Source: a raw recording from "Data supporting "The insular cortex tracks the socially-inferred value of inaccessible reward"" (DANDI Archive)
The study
Male mice learned that a cue predicts a chocolate milkshake. On separate days they were given the cue with the reward out of reach while three other mice, one other mouse or no mouse could get it; a test with innocuous and painful stimuli followed. The study asks how the insula represents a reward only others can reach, and whether exclusion changes responses to pain.

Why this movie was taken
It is one of many recordings, made to compare these conditions; here one other mouse has access. Awake male wild-type C57BL/6J mouse Cage20-M4, lowest rank in its cage. A head-mounted one-photon miniscope images anterior insular cortex through a GRIN lens; GCaMP7f brightens when neurons are active. Left: fluorescence. Right: same field, dF/F against each pixel's 25th percentile in this clip, -7.4% (black) to +60.1% (white). 200 frames, about 0.3 s apart (3 raw frames averaged each), 0 to 59.7 s, starting 23.1 min into a 54 min recording. Cue times and scale unknown. Stored motion-corrected, 8-bit and apparently spatially filtered: dF/F is only relative, and dark halos may be artefacts. The clip was not chosen for its content.

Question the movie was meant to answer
Does activity in the insular field change during this minute, and if so where, when and for how long?

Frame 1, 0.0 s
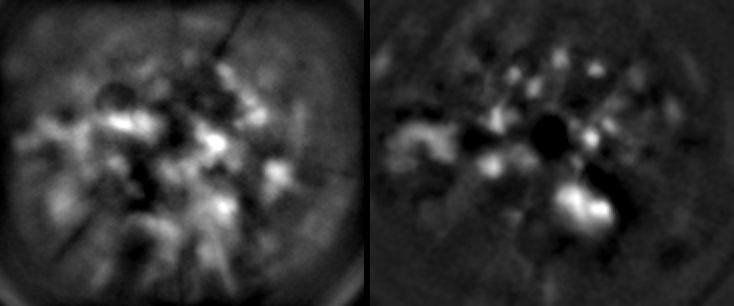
Neurons of the anterior insular cortex are being watched in an awake, low-ranking mouse, 23 minutes into a session in which one other mouse can reach the milkshake and he cannot. The insula combines taste and visceral signals with pain, arousal and social context, so the study asks whether its neurons represent a reward available only to others. When a neuron fires, calcium enters through voltage-gated channels and binds GCaMP7f, which brightens; pumps and exchangers then clear the calcium. In mouse visual cortex GCaMP7f usually loses half its signal within a few tenths of a second (PMC10060165), but strong, long GCaMP expression can slow the signal (PMC9699699), so a bright cell in a single frame may have fired recently and need not be firing now.

Activity is already under way and is sparse and uneven. About ten compact, soma-sized spots exceed their own clip baseline, while most of the field stays near it. The strongest signal is a pair of touching bright zones, probably neighbouring neurons active together, though one-photon blur could merge cells or add neuropil. A broader curved patch at one side is more likely neuropil or several defocused cells. The thin dark lines in the raw fluorescence are probably blood vessels absorbing light. The black disc amid the active cells could be a neuron quieter than its baseline, but filtering can create such a hole. With cue times unknown, this activity cannot yet be tied to cue, reward or movement.

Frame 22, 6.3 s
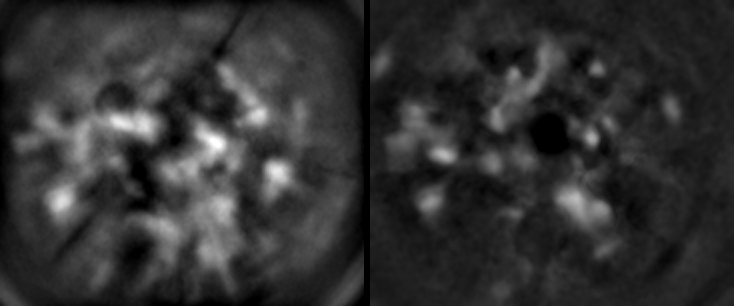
The active set of neurons is shifting over a few seconds, with some signals fading as others switch on. The brightest pair dims steadily from the start, and most sites that began bright fade with it, to roughly half to three-quarters of their starting dF/F by 6 s. This is far slower than GCaMP7f usually clears, but because separate cells fade at a similar pace, slow removal of calcium from the indicator explains it at least as well as each cell lowering its firing. The broad curved patch also weakens and breaks up. Out of it rise single sites: a compact cell at its edge climbs between 1 and 2.5 s, and a second site from about 2 s to 5 s. Below them, a soma-sized zone rises from about 3 s and peaks near 6 s, also clearly in the raw fluorescence. Bleaching or a uniform brightness drift would not produce these opposite changes.

Between the upper spots, an elongated band forms early and reaches farther by 6.3 s. This could be neuropil or overlapping defocused cells, though altered vessel absorption is possible. The dark zone beside the fading pair fades with it, as expected of a filtering halo. The black disc persists over dim tissue, where a small baseline exaggerates dF/F, so it is weak evidence for a silenced neuron.

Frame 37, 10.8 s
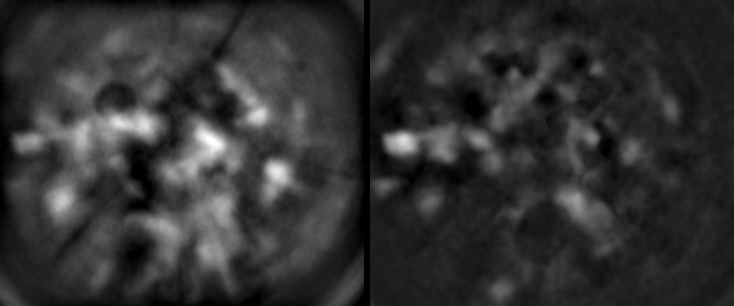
A neuron at the margin of the field becomes the most active element, while several earlier signals fade. Its soma-sized signal turns up from about 6 s, peaks near 9.3 s and has begun to fall by 10.8 s, and the raw fluorescence rises by about two-thirds there too. A climb of 3 s is slow for GCaMP7f, so calcium probably kept entering as the cell fired repeatedly. Beside it, the compact cell at the edge of the former curved patch merges into a broader signal because a neighbouring site, which had been fading, rises again to peak near 9 s; two neighbouring cells can explain this better than one spreading source. A third spot farther inward emerges above its baseline from about 7 s and strengthens to 10.8 s. These seconds-long offsets are too slow for direct synaptic relay and may reflect different responses to shared input, or coincidence.

The original bright pair keeps fading, and so does the lower soma-sized zone that peaked near 6 s, both smoothly, as a slowly clearing signal would. The black disc fills in by 10.2 s without clear neuronal brightening, so it was a temporary low signal, still of uncertain origin. New dark areas bordering the active group are probably filtering halos.

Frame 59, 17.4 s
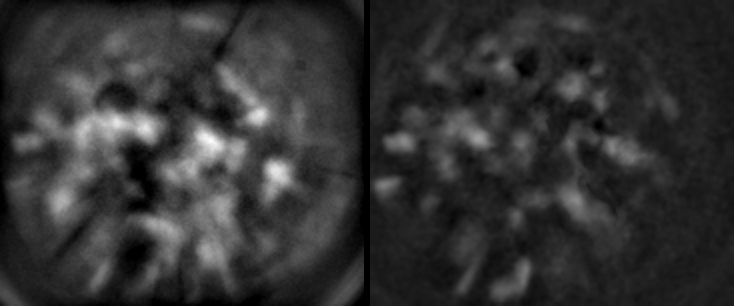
Activity passes from one dominant cell to a more dispersed set of neurons, with no field-wide surge. The marginal neuron's signal falls smoothly through the interval but is still above baseline at 17.4 s; like other sites it keeps more than two-thirds of its peak 3 s later, so the tail does not show that it is still firing. The smaller spot beside it, already weakly active, behaves differently: it dips and then rises again near 14 s, which does require fresh calcium entry. The third spot farther inward also rises in steps and is brightest at about 15 s.

New activity starts at separate times. A soma-sized zone in the upper field switches on between 10.5 and 12 s and fades slowly; a small cell near the active side brightens at about 13 s and is still about two-thirds as bright at 17.4 s. A patch across the field builds from about 13.2 s to a peak at 15 s, and a lower spot broadens after 16 s, perhaps as a neighbour joins. A narrow streak appears by 12 s in raw fluorescence too and fades as slowly as the cells; it could be a dendrite or defocused cells seen between vessels.

The elongated band fades by about 14 s. Staggered onsets suggest differing inputs or response times, but no known event explains them.

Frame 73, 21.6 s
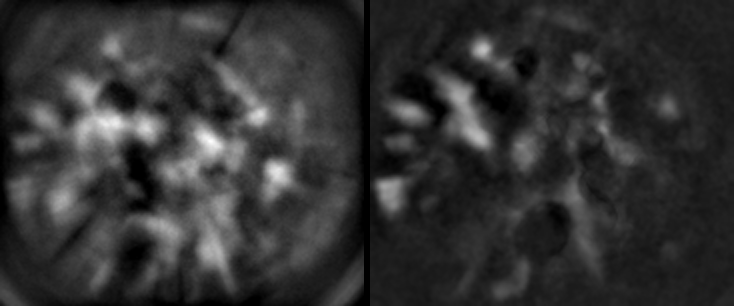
Activity builds in a cluster on one side of the field, with a smaller response in the centre, so this is local recruitment and not a field-wide surge. A signal at the extreme edge of that side climbs from 17.4 s to a peak near 18.9 s, its third rise, and then fades slowly. A neighbour farther in switches on between about 16.5 and 18.6 s and is brightest near 21 s. From about 18.5 s a band grows beside an already active inner spot, and by 21.6 s it links two zones. Its upper part climbs for over 3 s while the inner spot gains little, so it is probably a separate neuron blurring into its neighbour and not a signal travelling along one process; so long a climb suggests repeated firing. A compact cell above it rises sharply between 19.5 and 21.6 s; raw fluorescence brightens there too.

Two sites away from the cluster also rise between about 17 and 18.6 s: a soma-sized zone in the centre and a small spot beside the upper vessel. The patch across the field and the lowest spot fade. A round dark area in the lower field gains a brighter rim by 18.9 s, and narrow streaks sharpen near vessels. A filtering halo, slight focus shift or altered vessel absorption explains these better than silenced neurons. Shared input could drive the cluster, but its staggered onsets argue against one synchronous trigger.

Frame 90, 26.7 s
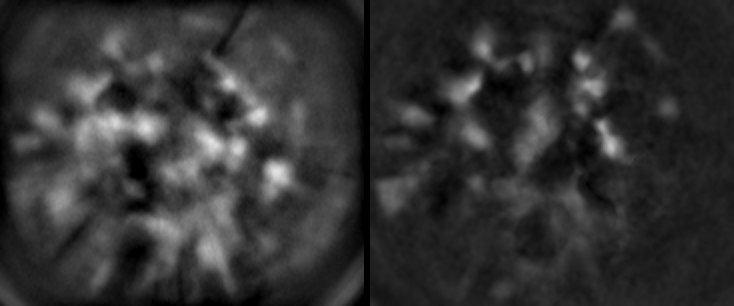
Activity shifts from the earlier cluster to neurons across the field, some signals fading as others switch on. A compact upper neuron, already rising at 21.6 s, peaks at about 23 s and then declines by about a sixth over 3 s. A second cell, closer to the middle, switches on between 22.5 and 23.7 s and stays bright, also in raw fluorescence. Both rise fast, as in a burst, and then fade at the slow pace common to cells in this field, so their persistence does not by itself mean continued firing. Several small zones between them strengthen in steps from about 24 s.

In the centre, a diffuse patch lengthens between 23.4 and 24.9 s; its soft edges suggest neuropil or defocused neurons. Meanwhile the earlier cluster weakens unevenly. Its linking band peaks near 23 s and then separates into two zones, supporting blurred neighbours over a single process, and a fresh site at its upper end triples its dF/F from about 24 s as the rest declines.

The upper black disc gives way to a small active spot that climbs from 22.5 to 24.5 s, while the round dark area lower down fades with its rim, as a halo or focus effect would. These onsets are spread over several seconds, which again argues against one synchronous trigger.

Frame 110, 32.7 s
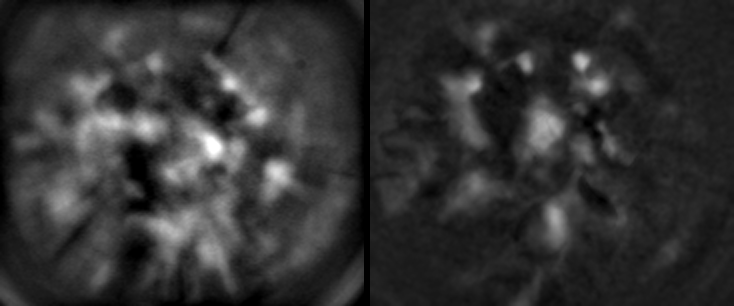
Activity turns over again: the older cluster at the side fades while central neurons, then lower ones, are recruited. The central patch stays long and diffuse until about 28.8 s, then strengthens into a compact zone by 30.6 s and is still high at 32.7 s. Probably one or a few neurons raised their firing within a weaker neuropil or out-of-focus signal, though dim tissue beneath inflates its dF/F. A neighbour gives firmer evidence: from about 28.8 s a bright soma-sized cell brightens in the raw fluorescence, while its dF/F rise is modest because its baseline is high. The cell beside it that switched on near 23 s fades smoothly, which may be only slow clearance after its burst.

Upper neurons do not merely persist. One at the upper side climbs from 27 s to a peak near 30 s and then falls; the small spot that replaced the black disc steps up at about 30 s, another upper zone rises from 30 to 32 s, and the compact upper neuron begins to rise again after 31.5 s. A repeated step needs new calcium entry, so these cells fired again.

In the lower field, an elongated zone appears by 31.8 s and sharpens within a second, with a diffuse patch and a narrow streak. This could be fresh firing, but the streaks near vessels leave a small focus shift possible. Recruitment remains local.

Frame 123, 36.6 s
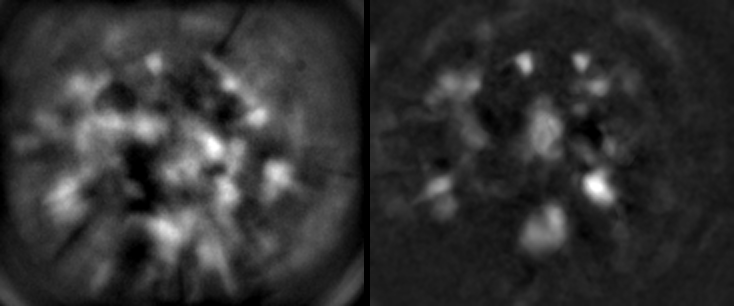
Two separate groups of neurons, on opposite sides of the lower field, switch on within about a second of each other. Between 33.9 and 34.8 s a soma-sized cell emerges where a dark slit had been, then climbs to become the strongest signal by 36.6 s. A cell across the field appears at 34.8–35.4 s, with a weaker neighbour following. Raw fluorescence brightens at both main sites, and climbs lasting some 3 s suggest that calcium kept entering through repeated firing. Their close onsets allow for shared input, but coincidence is possible.

The elongated lower zone gains a second lobe from 33.3 s, probably an adjacent neuron; the first peaks near 33.9 s and then eases while the second persists. The nearby streak fades by about 35 s and the diffuse patch loses half its signal within 2–3 s, faster than most cells here, and the slit goes too; these are better explained by neuropil or a small focus or vascular change. The lower zone fades only slowly, as cell bodies here do, which favours real firing there.

The central patch declines slowly, while the upper cell over the former black disc steps up a second time between 34.5 and 36 s, so activity remains local.

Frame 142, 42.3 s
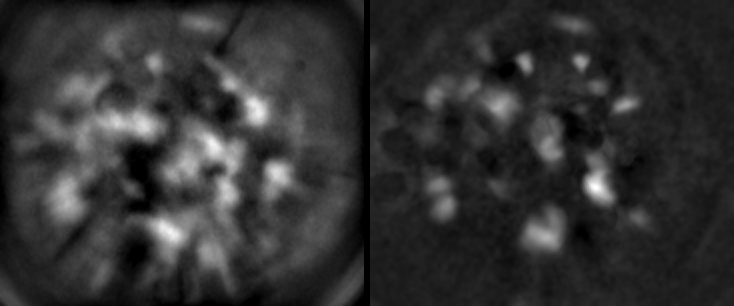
More neurons join the active set at staggered times, while the strongest cell, at the side of the lower field, peaks near 37.5 s and is still bright 5 s later. Its raw fluorescence meanwhile slides down smoothly and keeps about 80% of its rise after 3 s, the same tail as other cells in the field, so it may be clearing calcium slowly after one long burst. In the upper field, a broad zone rises from 38.4 s, plateaus by about 40.5 s and holds through 42.3 s. Its soft edges suggest one defocused neuron or several with neuropil, and its dF/F is inflated because it lies partly over formerly dark tissue. Across the lower field, the cell that switched on near 35 s peaks at about 38 s and its neighbour, climbing since 35.4 s, peaks at 39.6 s; both then fade. A lag of nearly 2 s between adjacent cells is hard to obtain from a shared focus or brightness change.

The lower end of the central patch brightens sharply at 38.4 s and then eases, supporting more than one source there. An elongated signal appears near the far upper margin by 38.4 s and persists, also in raw fluorescence. Finally, a cell at the side of the upper field starts to brighten at 40.5 s and climbs steeply from 41.4 s, clearly in raw fluorescence, while one lower lobe begins a new rise. Recruitment is wider, but still not synchronous.

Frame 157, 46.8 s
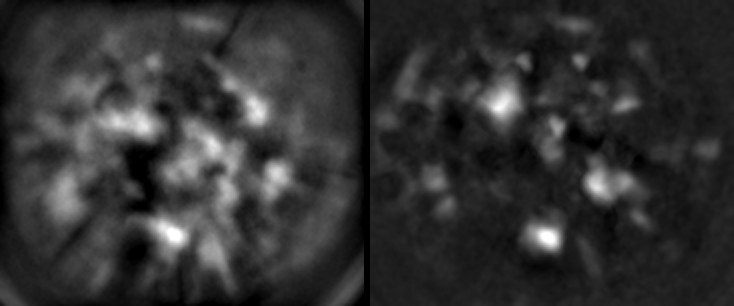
Several neurons far apart in the field step up close together, and activity then concentrates in a few strong sites. Between 42.0 and 43.2 s the upper side cell completes its rise, a compact central cell switches on at the edge of the fading diffuse patch, a spot lights at the opposite margin, and a neighbour of the side leader begins to climb. One lower lobe rises at the same time, from 41.4 to 43.5 s, and makes a second step between 45 and 47 s, clearly in raw fluorescence too; its companion has been fading since its own earlier peak. The lobes therefore look like two neurons with separate bursts and similar slow tails, and need not oppose each other. Shared input is possible, though coincidence remains open.

The broad upper zone steps up between 43.5 and 45.3 s and gains a compact core, which suggests renewed firing in one or a few neurons. The upper side cell and the leader's neighbour then hold level for about 3 s, where most cells would lose a fifth of their signal, so these two probably did keep firing. The compact central cell and the former leader decline slowly.

Faint marginal spots and streaks appear from about 43–44 s; these may be neuropil, defocused cells or a small focus shift. There is no field-wide surge.

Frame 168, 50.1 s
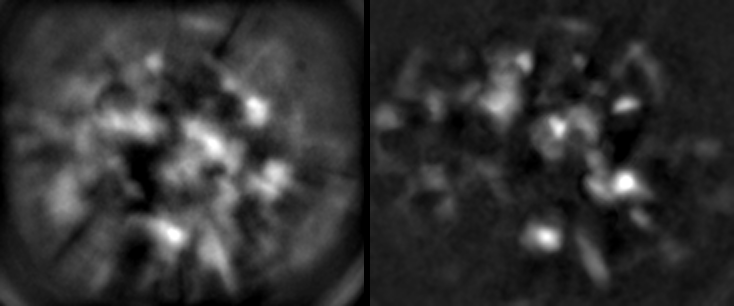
The lead passes between neighbouring neurons at the side of the lower field. The cell that led from about 36 s keeps fading smoothly, while its neighbour climbs from 47.7 s and is the strongest signal by 50.1 s, also brightening in raw fluorescence. The 2 s climb suggests repeated firing; the opposite trends support separate neurons, though not inhibition of one by the other, since the first was already fading at the usual slow rate.

Between 47.1 and 48.3 s the upper side cell brightens again, the compact central cell nearly doubles and the spot at the opposite margin rises. With the side neighbour, these are the same four sites that stepped up together about 5 s earlier, which makes shared input to a scattered group a reasonable guess. Faint streaks then, a growing lower streak and a new dark zone leave a small focus or vascular change possible, but the bright cells change too much for sideways movement to explain them. A curved patch beside the central cell builds until about 50 s, probably neuropil or defocused neurons.

The broad upper zone and the bright lower lobe fade, and an upper compact cell starts a steep rise after 49.5 s.

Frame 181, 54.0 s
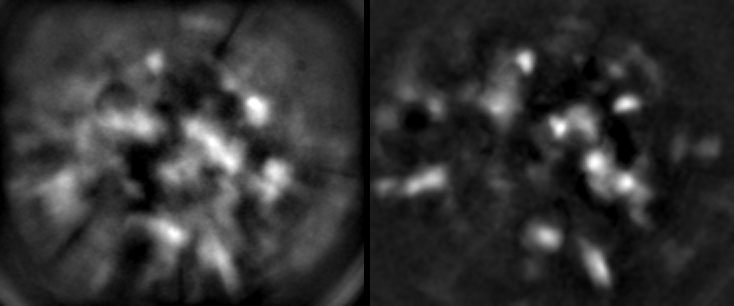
The active group extends along the side of the lower field again, as another neuron joins the one that led at 50.1 s. The site between it and the central group, weakly active before, starts up at about 49.8 s and climbs for nearly 3 s to a compact, soma-sized signal at 52.5 s, about as strong as the former leader. Raw fluorescence brightens there too. So long a climb suggests that the cell fired repeatedly on the way up; meanwhile the former leader gradually dims.

The upper compact cell, already rising at 50.1 s, nearly quadruples its dF/F between 49.5 s and 52 s, and the upper side cell makes a third step at about 51 s. Their rises overlap with that of the lower site, so shared input is possible, but one loose coincidence is weak evidence.

At the opposite margin, an elongated zone builds from about 50.5 s to nearly 54 s, and the lower streak doubles between 52.2 and 54 s. Their shapes, and a dark disc deepening nearby, leave defocused neurons, neuropil or a small focus or vascular change possible. The bright lower lobe and the diffuse patch on the inner side of the central cell fade, while the curved patch on its other side holds, so activity is again redistributed locally with no field-wide rise.

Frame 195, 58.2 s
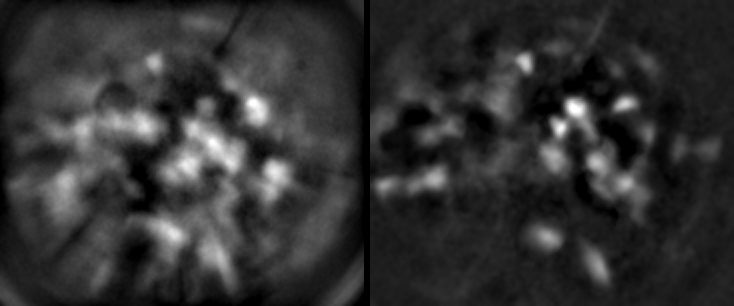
Activity returns to the central group as two neighbouring sites switch on within about a second of each other, while the cells at the side of the lower field fade. The curved patch beside the compact central cell, which had held steady, brightens from about 55 s and sharpens into a soma-sized core with a tail. The core more than doubles its dF/F in 2 s, is the strongest signal by 56.7 s and stays high, so a neuron there probably fired repeatedly during the climb; the tail could be a dendrite or a defocused neighbour. Raw fluorescence shows a new spot too, but dim tissue inflates its dF/F.

Just below the compact cell, a broader zone rises from about 54.6 s, peaks near 56.7 s and then eases, also clearly in raw fluorescence. The compact cell dips meanwhile and recovers by 57.6 s. A loss of over a quarter of its signal in about 2 s is faster than cells in this field usually fade, so a halo from its brightening neighbours is more likely than a fall in firing. Late in the interval an upper compact cell steps up again, from about 57.5 s.

A line along the upper vessel and spreading dark zones on the opposite side suggest a small focus or vascular shift, so the near-coincidence is only weak evidence of shared input.

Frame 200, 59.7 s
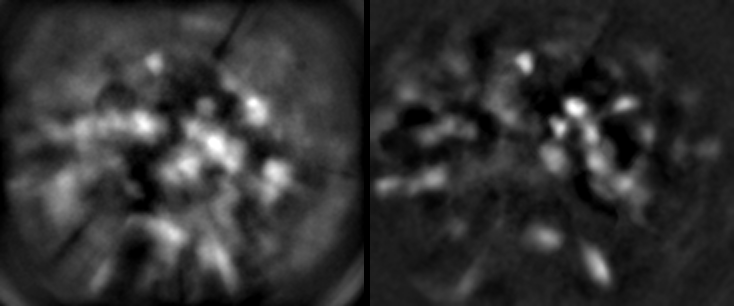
The central group stays active as its recruitment extends to one more site. The tail below the brightest core gains a distinct lobe from about 58 s, which more than doubles its dF/F by 59.7 s while the core barely changes. Raw fluorescence also brightens there. A lobe that rises independently of the core makes a neighbouring neuron likelier than the dendrite I suggested, though the two still blur together. The compact cell and the broader zone below it ease slightly, as slowly clearing signals would. On the opposite side, a site from the earlier side cluster lights up again after 58 s.

The lower streak intensifies at the end, while a faint streak in the opposite lower field appears by 58.8 s and then weakens. The line along the upper vessel fades too, so a small focus or vascular change may contribute to these streaks.

Over the minute, activity has moved among local groups without a field-wide surge. Cells typically rise over 1–4 s and then fade over several more, so the onsets tell more about firing than the long tails do. Without cue or behaviour times, it cannot be linked to the unreachable reward.

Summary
Insular neurons combine taste, visceral, pain and social inputs. When they fire, calcium enters and GCaMP7f brightens. Over this minute, activity moved among small local groups. A bright pair dominated at 0 s and faded while a marginal neuron rose, peaking near 9 s. By 17.4 s activity was weaker and dispersed; a side cluster then formed by 21.6 s, with a smaller central response. Upper neurons switched on from about 21 s and again near 30 s, central ones strengthened near 30 s, and lower groups followed at 32–37 s. From 36.6 to 54 s, the leading signal at the side of the lower field passed between adjacent sites as a broad upper zone rose and fell. From 55 s the central group became strongest and stayed active to the end. Signals rose over 1–4 s, which suggests repeated firing during the climb, then faded slowly: most sites kept 70–90% of their peak after 3 s. Published GCaMP7f signals in mouse visual cortex halve in a few tenths of a second (PMC10060165). Because nearly all sites share this tail, slow calcium clearance or strong indicator expression, which can slow GCaMP signals (PMC9699699), is as plausible as continued firing.

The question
Partly answered: activity clearly changes, locally and at staggered times, with no field-wide surge; rises across the field cluster in time no more than chance predicts. The frames at 0.0, 17.4, 36.6, 50.1 and 59.7 s show different dominant sites: a lower pair, dispersed weak cells, lower-side and central zones, the side neighbour with upper and lower zones, then the central group. Onsets are fairly well timed, but how long each neuron fired is not known, because the slow tail outlasts the rise. An upper compact cell stepped up at least four times after 22 s. Brightening in raw fluorescence supports the strongest sites, and remaining sideways movement is too small to produce them; filtering and focus or vascular changes may still contribute elsewhere. A tone-only clip from the same mouse shows the same kind of staggered, slow-fading local activity, so nothing here is specific to exclusion. Without cue times or behaviour, the changes cannot be linked to it.

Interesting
1. Adjacent sites switch on at different times: the two lower lobes, and the side neighbours. Different inputs would explain this. Inhibition between them is not needed, since the earlier cell was already fading at the usual rate. I am fairly sure they are separate, unsure of the cause. Source extraction over the whole session, then two-photon imaging with interneuron silencing, could test it.

2. Four scattered sites (upper side, compact central, side neighbour, opposite margin) stepped up together near 42–43 s and again near 47–48 s. They may share an input such as arousal or a visceral signal. I have low confidence, because they were picked after the fact and the field as a whole shows no excess synchrony. Simultaneous pupil, licking and heart-rate recording, over many repeats, would test it.

3. Slow tails are shared by nearly all sites and also occur in the tone-only clip and in two other mice. They may reflect calcium buffering or strong expression more than persistent firing. I am fairly sure of the tail, unsure of its cause. Cell-attached recording during imaging, or lower expression, would separate these. Dark zones and vessel-adjacent streaks, as at 59.7 s, are a different matter and need a calcium-independent reference channel.

